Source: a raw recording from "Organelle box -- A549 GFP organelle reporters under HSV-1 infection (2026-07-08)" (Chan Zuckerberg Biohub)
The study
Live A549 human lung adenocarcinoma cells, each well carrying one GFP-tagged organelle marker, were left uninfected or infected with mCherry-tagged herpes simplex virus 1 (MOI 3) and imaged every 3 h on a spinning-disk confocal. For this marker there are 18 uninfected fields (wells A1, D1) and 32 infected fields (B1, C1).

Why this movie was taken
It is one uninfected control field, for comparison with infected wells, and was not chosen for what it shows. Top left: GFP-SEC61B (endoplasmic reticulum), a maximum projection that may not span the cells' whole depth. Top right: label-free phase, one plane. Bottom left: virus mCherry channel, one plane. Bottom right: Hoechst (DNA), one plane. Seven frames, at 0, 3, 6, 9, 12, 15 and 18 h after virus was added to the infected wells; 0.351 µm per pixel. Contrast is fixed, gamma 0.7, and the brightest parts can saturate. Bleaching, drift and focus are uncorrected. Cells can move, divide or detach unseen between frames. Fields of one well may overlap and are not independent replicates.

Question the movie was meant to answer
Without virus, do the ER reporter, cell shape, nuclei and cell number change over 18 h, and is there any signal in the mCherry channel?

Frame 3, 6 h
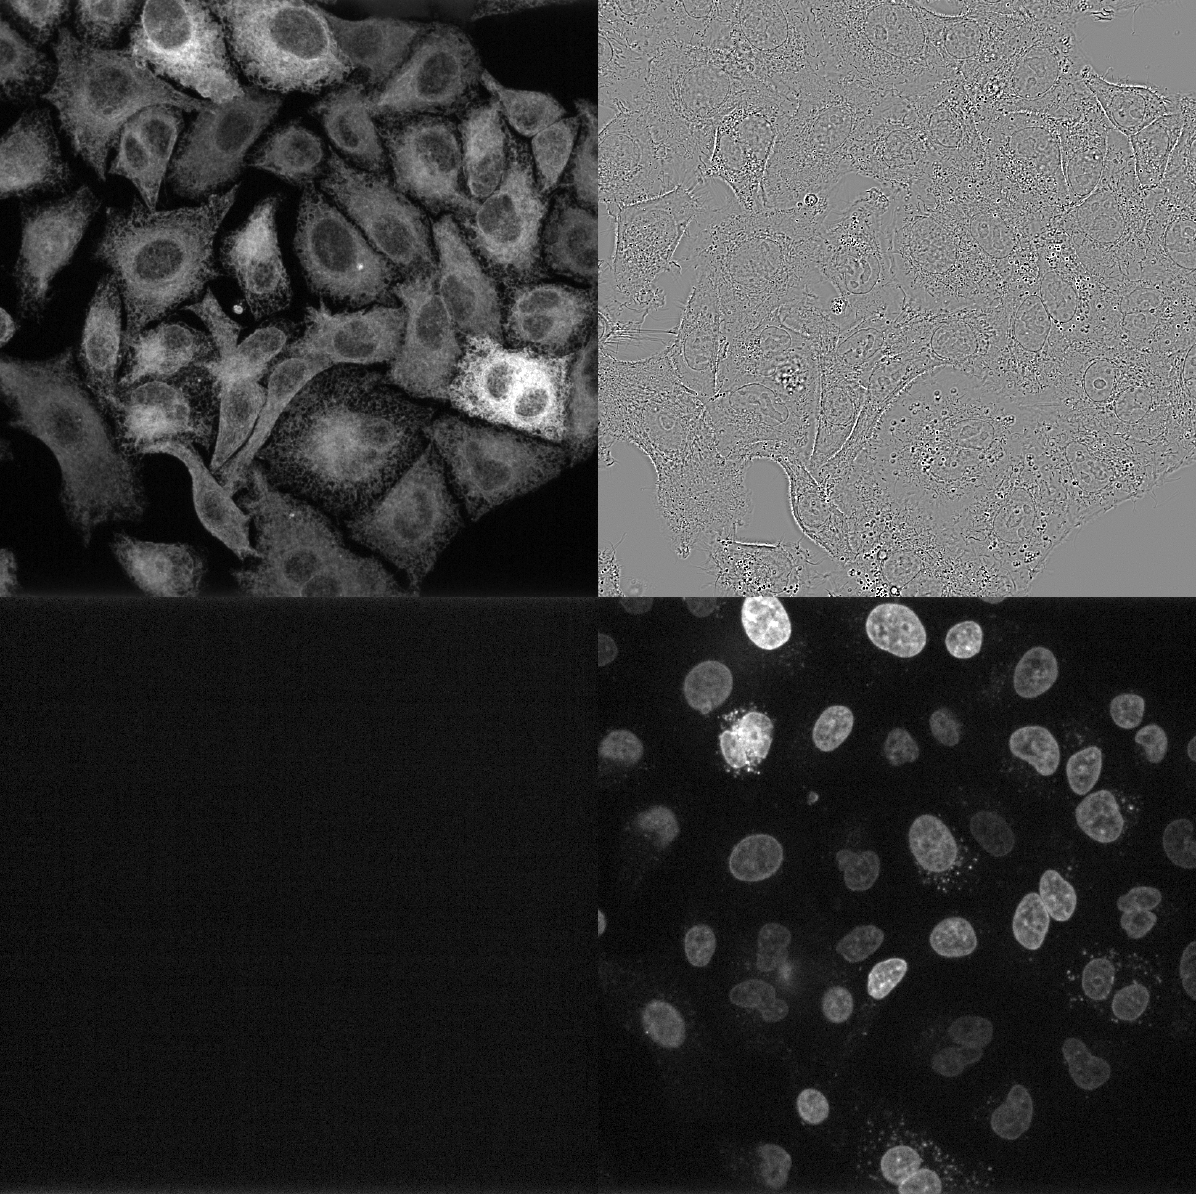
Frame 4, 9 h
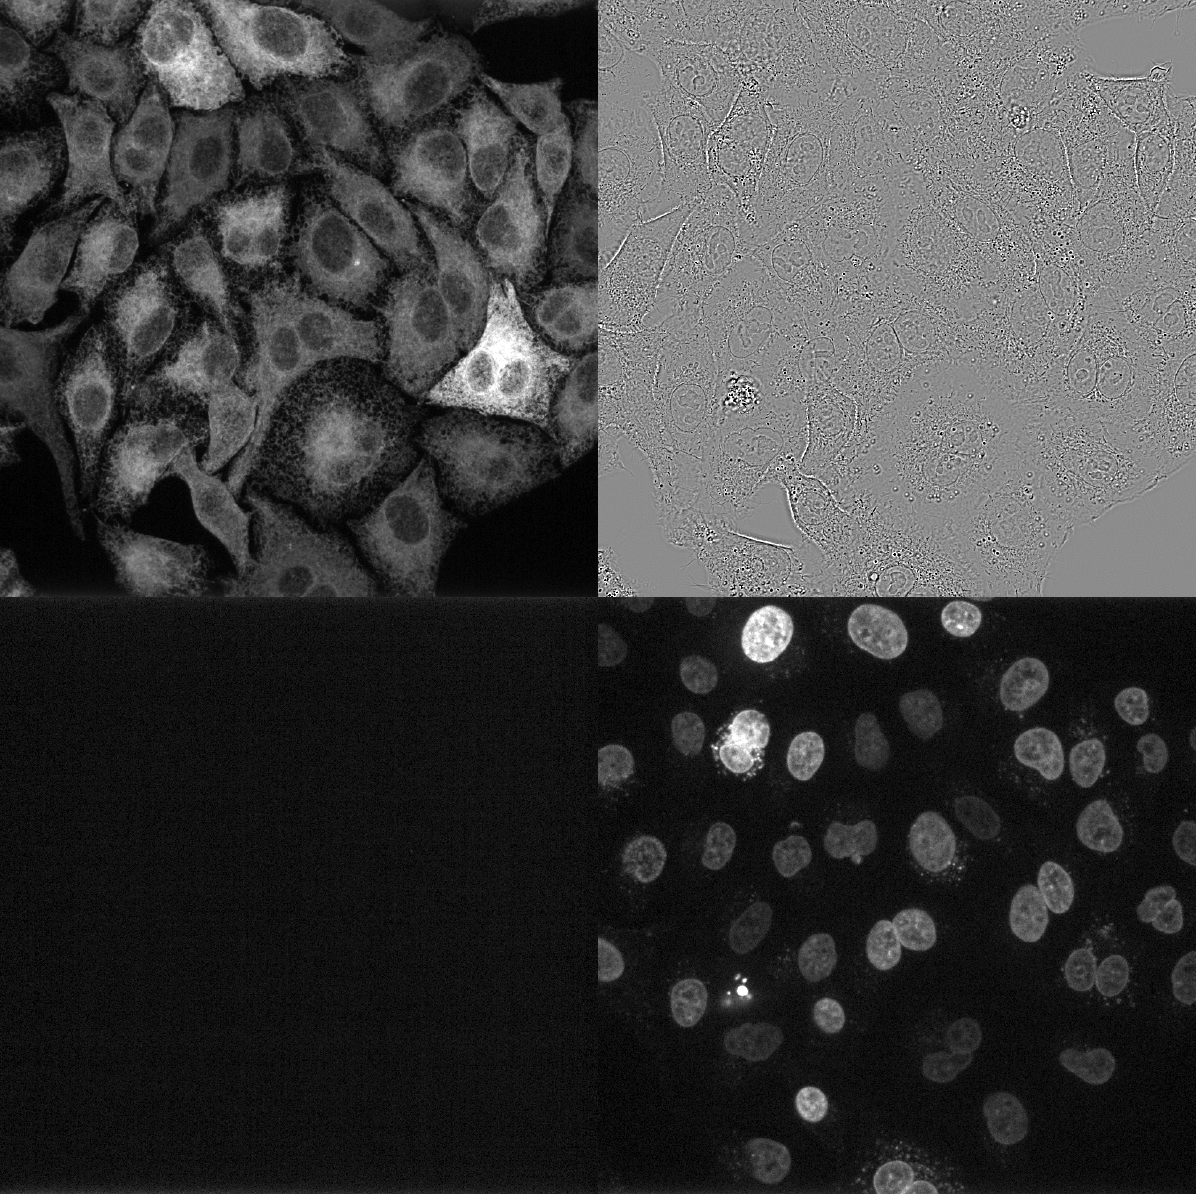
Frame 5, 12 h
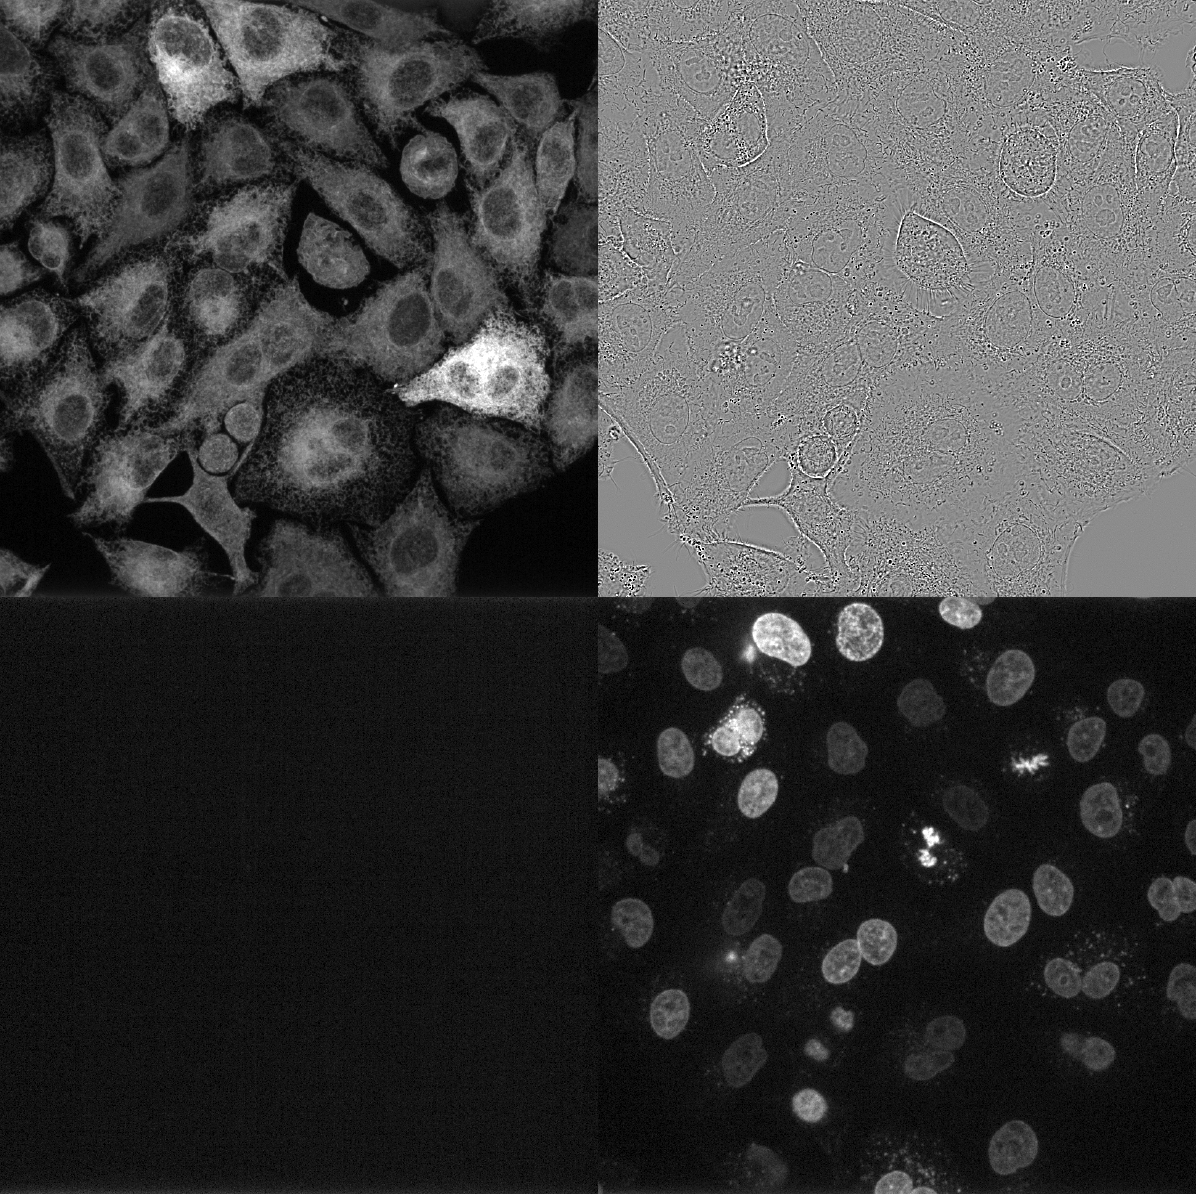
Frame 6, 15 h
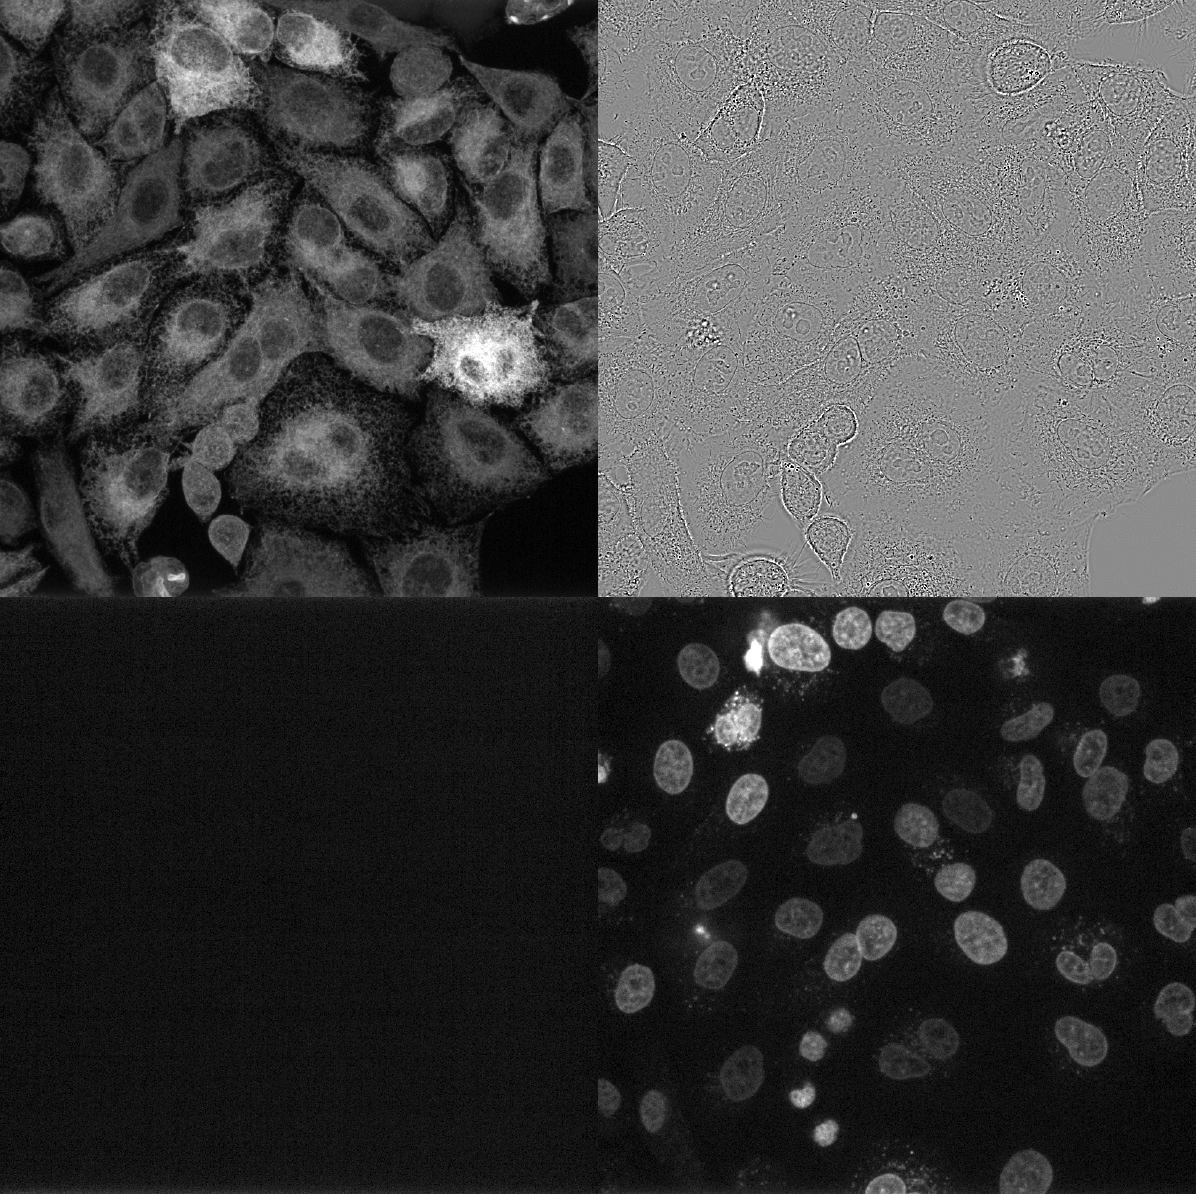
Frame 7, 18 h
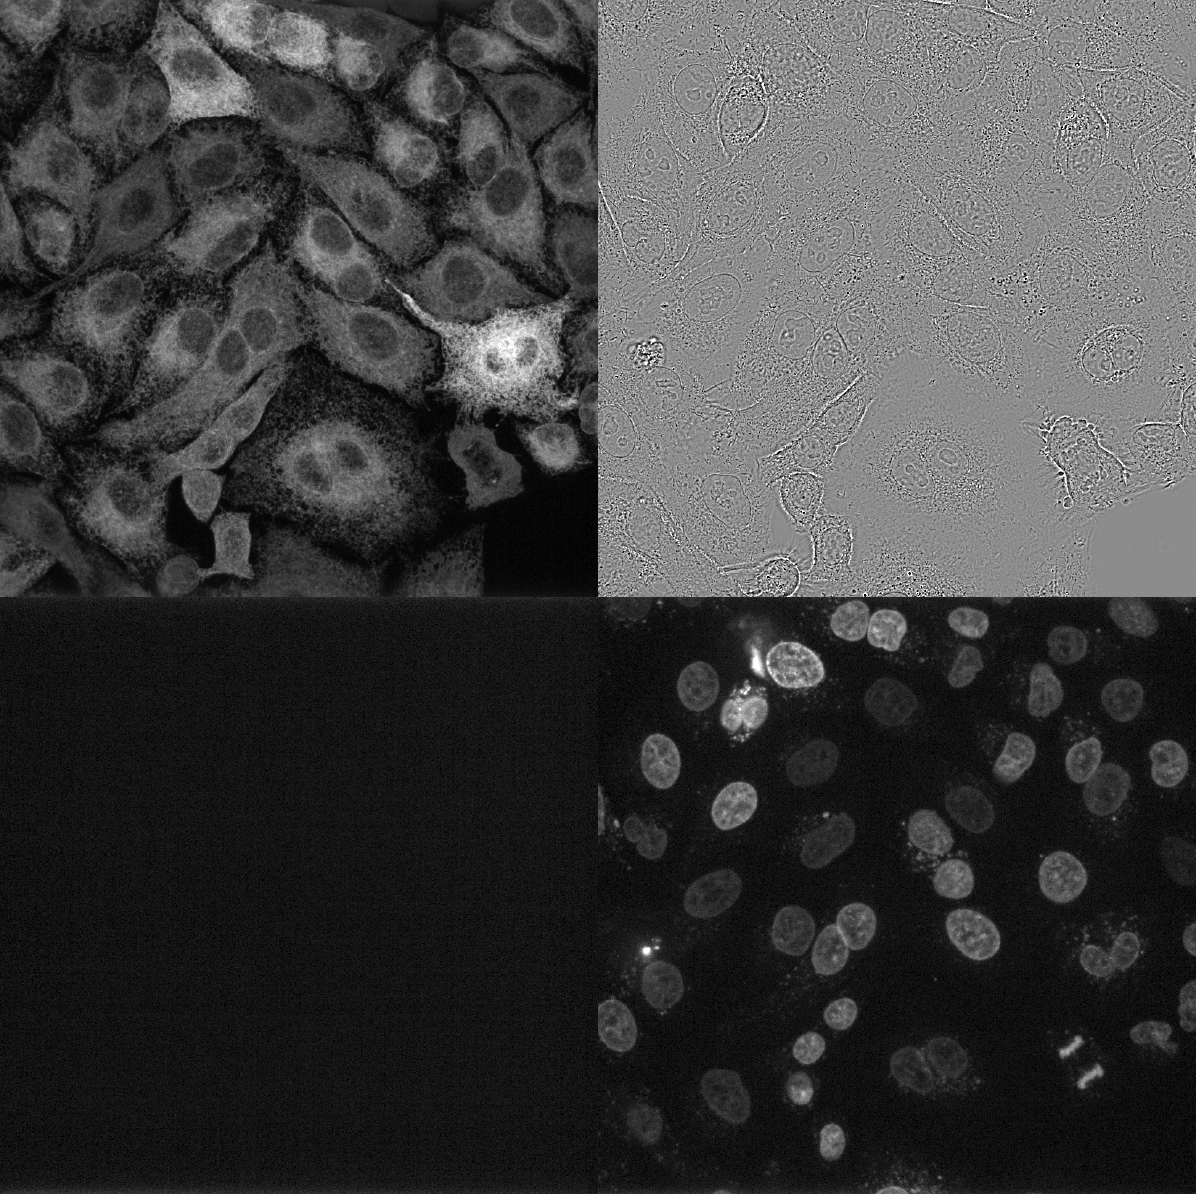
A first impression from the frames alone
SEC61B concentrated in straight, rigid-looking bars in a rounded cell, cleared within 3 h. Frames: at 15 h a rounded cell holds two straight SEC61B bars, the brighter about fourfold above the rest of the cell (notes). They are absent at 12 h and at 18 h, when a smaller cell with a nuclear rim lies there. Straight bars differ from the even or cisternal ER expected in mitosis. Known: raised levels of ER membrane proteins can produce stacked, organised smooth ER, and mitotic ER can form sheets. Inference: transient stacking of ER sheets during mitosis, promoted by reporter dimerisation or overexpression. Bars also occur in a condensed-chromatin cell of the other control well, so virus is not needed. In infected wells such bars could be misread as viral ER remodelling.

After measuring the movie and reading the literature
Dividing lung cells can hold dense ER plates
In uninfected lung cancer cells, the label for the endoplasmic reticulum gathered into dense, sometimes straight-edged patches in 6 of 14 cells with condensed chromosomes and in one further rounded cell, while no such patch was found around 556 non-dividing nuclei; what the patches are made of is untested.

The decisive tests could not be run: there is no z-stack, electron microscopy, untagged marker or fast imaging here. So what follows shows where dense ER patches occur, not what they are made of or why they form.

In a dividing animal cell the endoplasmic reticulum (ER) is cleared from the spindle and tends towards sheets. The first reader saw straight bright SEC61B bars in one rounded control cell at 15 h. They are real. The main bar measures 6.3 x 2.7 µm, peaks at 4.4 times the cell median, is not saturated and has no counterpart in DNA, mCherry or phase. The patch detector finds none there at 12 h or 18 h. That cell's mitosis is inferred from rounding, retraction fibres and the lack of an interphase nucleus; its chromosomes are out of view.

Other cells carry the case. Of 14 hand-listed cells with condensed chromosomes in four control fields, 6 hold a comparable patch and one a weak one. With the target it is 7 of 15. Both control wells contribute. Around 556 interphase nuclei none was found once all 49 detector hits were viewed; before viewing, the detector still fires less often there (49 of 556 against 7 of 14, p = 0.0001). Picking and viewing were not blind. Small ER foci of other shapes do occur in interphase.

Several measurements narrow the claim. Seven of the 14 cells have essentially no patch, including three in prometaphase or metaphase. Restriction to metaphase is not shown (6 of 10 against 0 of 3, p = 0.19). Clearance was seen in one cell only. Many patches are blobs or lenses rather than bars. The reader's cause, reporter overexpression or dimerisation, finds no support within this line: reporter level is the same with and without patches (p = 1.0), although a tag effect common to all cells remains possible.

Best explanation: local packing of ER into dense sheets or stacks in some dividing cells, about 65%. The maximum projection could have turned a vertical sheet into a bar, and this is the main rival. Chromosome sheathing is another, because Hoechst is one plane and two cells show partial overlap. Infection could not be tested, since the two infected movies opened had no clear metaphase.

The record reports none of this and has no paper. The nearest opened paper, PMC9066052, shows layered ER around misaligned chromosomes with the same marker. Left as new are patches apparently apart from chromosomes, in A549. Ten searches found no such report but cannot exclude one. Such patches occur without virus, so they should not be read as viral remodelling.

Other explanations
1. Projection (18%): the maximum projection could render a sheet edge-on to the plane as a bar, and round cells are tall. Against: a maximum does not add up layers, contrast reaches 4-5x, and 7 of 14 cells with condensed chromosomes have essentially no patch. It cannot be excluded without the z-stack, and would make the bar a vertical sheet rather than a stack.
2. ER sheathing misaligned chromosomes (8%): known with this marker in HeLa (PMC9066052). Small rings in D_1_1 at 9 h look compatible. Against: most patches lack Hoechst; but Hoechst is a single plane, so out-of-focus chromosomes are not excluded, and two cells show partial overlap.
3. Multilamellar ER rods (5%): SEC61B-positive, rigid, found in type II alveolar cells at 37 °C; A549 is type II-like (established knowledge). Against: diameters peak at 0.6 µm in COS-7, and no link to mitosis in the passages read. Stage temperature here is not stated.
4. Dying cell, saturation, bleed-through or splice (4%): one dying cell in A_1_2 at 6 h has bright ER patches, but the cells counted have chromosomes, not pyknotic nuclei. One patch, in A_1_2 at 0 h, does reach display saturation (255); the target does not.
Annulate lamellae are a possible identity of stacks, untested.

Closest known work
Nearest opened: PMC9066052 (passages). Same: GFP-SEC61B, mitotic human cells, dense ER beyond the spindle zone, three to four layers around misaligned chromosomes. Differs: the layers follow a chromosome; most patches here show no Hoechst in the imaged plane. Left as new: dense patches apparently apart from chromosomes, in A549, in about half of listed dividing cells.
PMC13081923 (passages; 2026 preprint): rigid multilamellar SEC61B-positive rods, and giant sheets with sharp linear edges, below 30 °C, and rods in type II lung cells at 37 °C. Differs: thin hollow rods, temperature or lipid driven, no mitosis in passages read.
PMC2737311 (passages): stacked smooth ER after overexpression of tagged ER proteins; cites Sec61 fusions doing so; finds dimerisation not needed for calnexin. Differs: not tied to mitosis.
PMC6019657 (passages): overexpressed SEC61B bundles ER with microtubules, prevented by a large N-terminal tag. Differs: no mitotic patches in passages read.
PMC13337110 (passages): mitotic sheet ER moves away from centrosomes. No dense plates in passages read.
PMC13180977 (passages): annulate lamellae in normal somatic cells, G1 focus.
Not opened, abstracts only: PMC5021524, PMC6238531 (ER becomes sheets in mitosis; lunapark forms stacked discs in vitro).

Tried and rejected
Bright-spot detector: no output; its rerun was unspecific, 3583 hits with the target not in the top 60. Discarded.
Peak-to-median ratio: did not separate dividing from interphase cells. Interphase 95th percentile 2.83, 99th 3.67; several mitotic cells with patches fall inside it, because bright neighbours enter the circle.
Top-hat detector: also fires on 49 of 556 interphase nuclei. All 49 were then viewed: nuclear rims, bright perinuclear ER, neighbours and one dying cell, no bar. The 0 of 556 thus depends on unblinded viewing. It was tuned by hand and finds the visible target.
Overexpression: tested, not supported. Metaphase restriction: tested, p = 0.19.
A skipped dividing cell in D_1_1 at 12 h was added: no patch (0 px).
Against interphase absence in general: a small bright cross between two nuclei in A_1_5 and two round foci in a multinucleate infected cell persist over several frames; smaller and differently shaped, but compact ER foci do exist outside mitosis.
Dividing cells were hand-picked from single-plane Hoechst, so the fraction is not a rate.

